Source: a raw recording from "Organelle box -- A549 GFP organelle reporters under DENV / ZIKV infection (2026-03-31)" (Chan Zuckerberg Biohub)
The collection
Live A549 human lung adenocarcinoma cells, each well carrying one GFP-tagged organelle marker, were imaged in 3D every 6 h in two uninfected replicate wells and in wells given dengue or Zika virus, so that organelles can be compared across conditions. For this marker the record lists 17 uninfected fields (wells A4, B4) and 9 dengue fields (well C4).

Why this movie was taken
It is one uninfected control field, from well A4; no virus was added. Left panel: GFP-tagged PEX3, a peroxisome marker, as a maximum projection that may not span the cells' whole depth, shown with gamma 0.7; the brightest parts can saturate. Right panel: label-free phase of the same field, one plane, reconstructed from brightfield. Spinning-disk confocal, 0.352 µm per pixel. There are only 4 frames, at 0, 6, 12 and 18 h after the first; filming began a few hours after virus was added to the infected wells. Cells can move, divide or detach unseen between frames. Contrast is fixed; bleaching, drift and focus are not corrected. The field was not chosen for what it shows and may be uneventful.

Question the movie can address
Without virus, how do the cells and the amount, distribution and brightness of the PEX3 signal compare across the four time points, as a baseline for the dengue wells?

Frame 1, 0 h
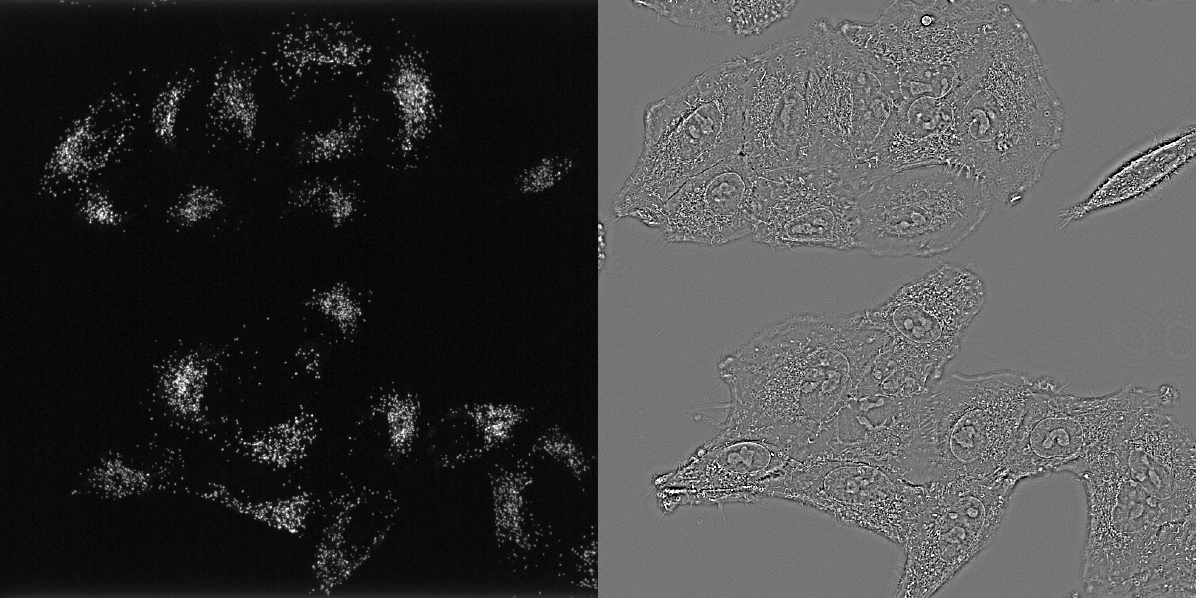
These A549 cells, a lung epithelial line, carry GFP on PEX3, a peroxisomal membrane protein that docks the carrier PEX19 so that other membrane proteins can be inserted. Peroxisomes oxidise very-long-chain fatty acids, help make ether lipids, handle hydrogen peroxide and, through MAVS, support antiviral signalling. They multiply by growth and fission as well as by new formation, and are removed by pexophagy. In other work, dengue and Zika capsid proteins bind PEX19 and peroxisomes are lost, although Zika capsid mutants that cannot bind PEX19 still cause loss (PMC8874546). This uninfected field shows how much the population varies without virus.

The cells look healthy at the start: most are flat and joined in two islands, with clear nuclei and nucleoli, while one spindle-shaped cell lies apart. No cell is clearly in mitosis. In the lower island, one spread cell has bar-like nucleoli in a faintly outlined nucleus, and its peroxisomes sit in a one-sided cluster, as in its interphase neighbours. PEX3 marks many separate puncta with little diffuse cytosolic signal, as expected for a membrane protein. In most cells the peroxisomes gather beside the nucleus, with stragglers toward the edges, probably because microtubule motors and tethers hold them near the cell centre. Cells already differ in peroxisome density and brightness, so comparison with dengue wells needs many cells. Puncta this close to the resolution limit cannot reveal true organelle size, and crowded ones may merge in projection.

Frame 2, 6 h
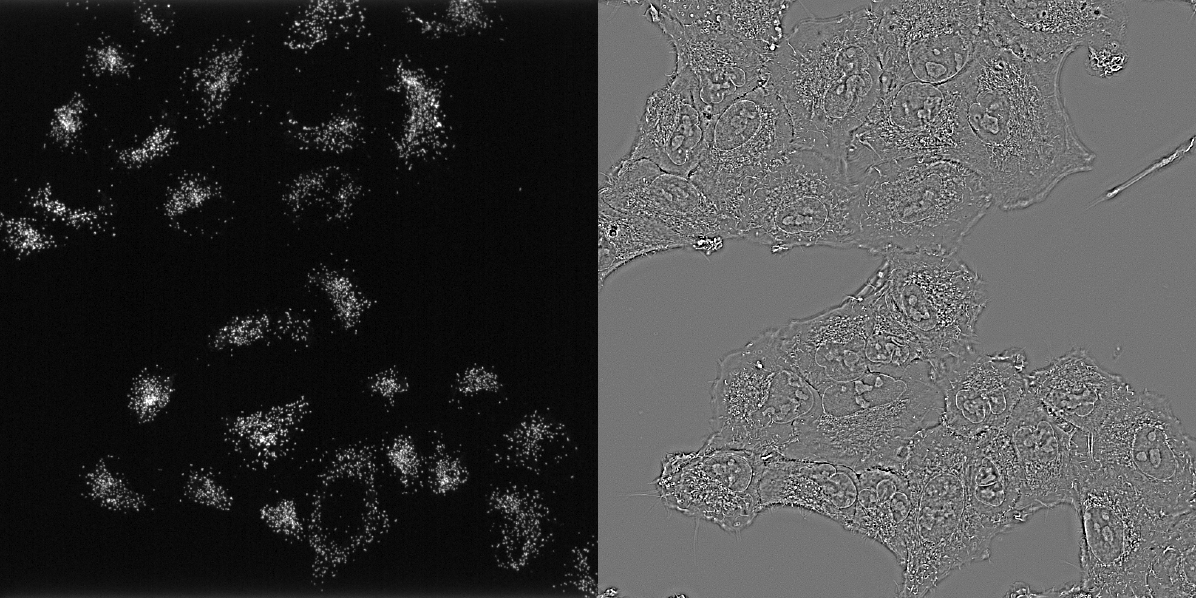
The uninfected culture keeps growing and rearranging while its peroxisomes persist. The two islands now touch, and the field holds about a third more PEX3 clusters but only about 16% more resolved puncta, so the added clusters are mostly small. Some upper-island cells clearly entered from beyond the field edges. Division probably supplied others: the lower island now has several smaller cells with compact clusters, including two side by side that may be sisters. The spread cell with bar-like nucleoli has not divided; it still holds one large, now clearly outlined nucleus and one cluster on the same side. An additional cell lies beside it, perhaps a daughter of a neighbour whose own cluster has become smaller.

Daughter cells share out existing peroxisomes at mitosis and rebuild them by growth and fission, so a small cluster need not mean pexophagy. PEX3 stays punctate, at an unchanged typical spot brightness, and mostly beside the nucleus. One lower-island cell instead has puncta loosely ringing its nucleus. The spindle-shaped cell has mostly left the field, leaving a thin process, so its missing PEX3 signal reflects movement. Counts per cell, rather than per field, make the fairer dengue baseline.

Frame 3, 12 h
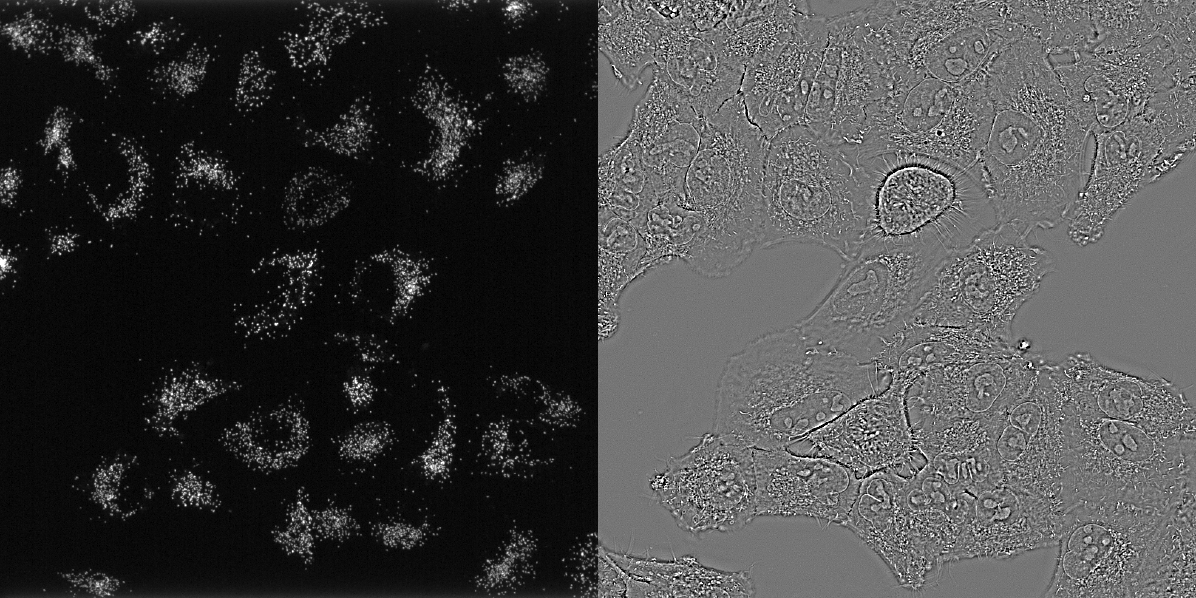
The uninfected culture is still proliferating, and one cell at the lower edge of the upper island is probably in mitosis. Flat at 6 h, it has rounded up on radiating retraction fibres, the actin-rich tethers left as a cell's margin withdraws, and its nuclear outline is gone. Its peroxisomes, previously gathered around the nucleus, now scatter through the cytoplasm around a sparser centre, probably excluded by spindle and chromosomes. In HEK293 and HeLa cells, peroxisomes clustered at the two spindle poles in metaphase (PMC2633614); no such pair of clusters is evident here. Low PEX3-GFP came before the rounding: at 6 h this cell's puncta were already about a third dimmer than the field's typical punctum. Its summed signal is now roughly a quarter lower still, but rounding makes a cell taller, so some puncta may lie outside the projected depth; this is not evidence of pexophagy.

The spread lower-island cell with bar-like nucleoli has drawn in its borders. It shows no clear nuclear outline, and its peroxisomes have left their one-sided cluster to ring a granular centre. It may be entering mitosis or simply contracting. Cells now occupy formerly bare ground beside the upper island, some probably by migration. Elsewhere PEX3 remains punctate and mostly juxtanuclear, so dengue comparisons should separate mitotic from interphase cells.

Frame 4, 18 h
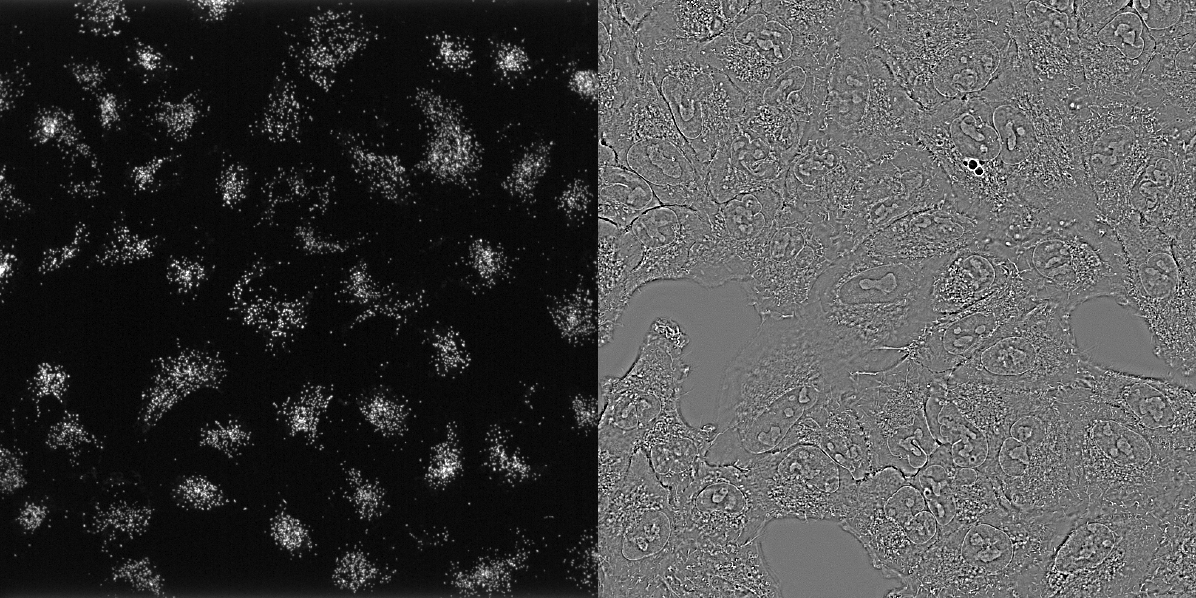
The uninfected culture is approaching confluence, with the two islands merged and bare ground reduced to roughly 5% of the field. PEX3 clusters are more numerous again, probably through both division and migration from outside the field, since cells now cover the lower-left ground that was empty at 12 h.

The rounded cell has gone, and two flat cells with visible nuclei lie about where it stood, probably its daughters, though six unseen hours leave their identity unproven. Their peroxisomes have left the mitotic scatter: one has a sparse, loose ring, the other a crescent beside its nucleus. Both have puncta about a quarter dimmer than the field's typical punctum, as the flat mother cell did before it rounded, so low PEX3-GFP was probably inherited rather than caused by mitosis. Their combined signal exceeds what was seen in the rounded cell, which fits some puncta having been missed in its extra height.

The contracted lower-island cell is gone too. Two flat cells with distinct nuclei and separate juxtanuclear clusters now share a straight border within the ground it once covered. They may be its daughters, but a neighbour could have moved in. Elsewhere PEX3 stays punctate, mostly juxtanuclear and similarly bright, with no general peroxisome loss. Because density rose throughout, dengue wells need time-matched, per-cell comparison.

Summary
PEX3 sits in the peroxisomal membrane and, with PEX19, inserts other membrane proteins, so the tagged puncta report the peroxisome population that A549 cells use for lipid oxidation, peroxide handling and MAVS signalling. At 0 h most cells lay flat in two islands, with peroxisomes gathered beside their nuclei, probably by microtubule motors. By 6 h the islands touched and PEX3 clusters were about a third more numerous, through entry from outside and probably division. At 12 h one cell had rounded on retraction fibres, without a nuclear outline, and its peroxisomes had scattered through the cytoplasm, probably in mitosis; a second, in the lower island, had contracted with its peroxisomes in a ring. By 18 h two flat cells, probably daughters, occupied the rounded cell's place, with sparse, dim peroxisomes in a ring and a crescent. Two more, possibly daughters, lay where the contracted cell had been. The sheet was then nearly confluent. Throughout, PEX3 stayed punctate with little cytosolic signal and showed no general loss.

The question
Partly answered. Without virus, clusters per field slightly more than doubled from 0 to 18 h, while resolved puncta and total PEX3 signal rose about 1.7-fold. Most interphase cells kept bright, separate, juxtanuclear puncta in all four frames, and typical spot brightness stayed within a few per cent, without bleaching or focus correction. The signal therefore rose mainly with cell number. Puncta per cluster may have fallen by about a fifth, as expected if cells were crowded or recently divided, but cluster counts depend on how neighbours are separated. In three other uninfected fields puncta rose 1.5- to 1.7-fold; in two dengue fields they rose about 1.5-fold at similar brightness, so no obvious dengue loss stands out, although nothing reports which cells were infected. The 12 h rounded cell shows that mitosis can scatter puncta without virus. Firm dengue effects need time-matched, density-matched, per-cell measurements across both uninfected wells.

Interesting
1. Low PEX3-GFP may pass through division. The cell that rounded at 12 h already had puncta about a third dimmer than typical at 6 h, while still flat, and its probable daughters at 18 h were about a quarter dimmer. Dimness therefore preceded mitosis, which suggests low tag expression in one lineage; missed depth may explain the extra drop while round. Confidence is moderate for the dimness and low for inheritance; film every few minutes in full 3D with a second peroxisome marker.

2. Peroxisome layout differs among neighbours and can change within one cell. Most cells have a one-sided cluster, but one lower-island cell rings its nucleus at 6 h, and another switches from a one-sided cluster at 0 and 6 h to a ring as it contracts at 12 h. This could reflect centrosome position, cell-cycle stage or shape. The pattern is clear, its cause unknown; label centrosomes, microtubules and a cell-cycle reporter.

3. One cell inside the lower island seems to hold two abutting rounded nuclei beside a single peroxisome cluster at 12 and 18 h. It may be binucleate after failed cytokinesis, with one shared organising centre, or have a single lobed nucleus, or be two cells with a faint border. Confidence is low; use membrane and DNA labels, then compare peroxisome number with nuclear number.

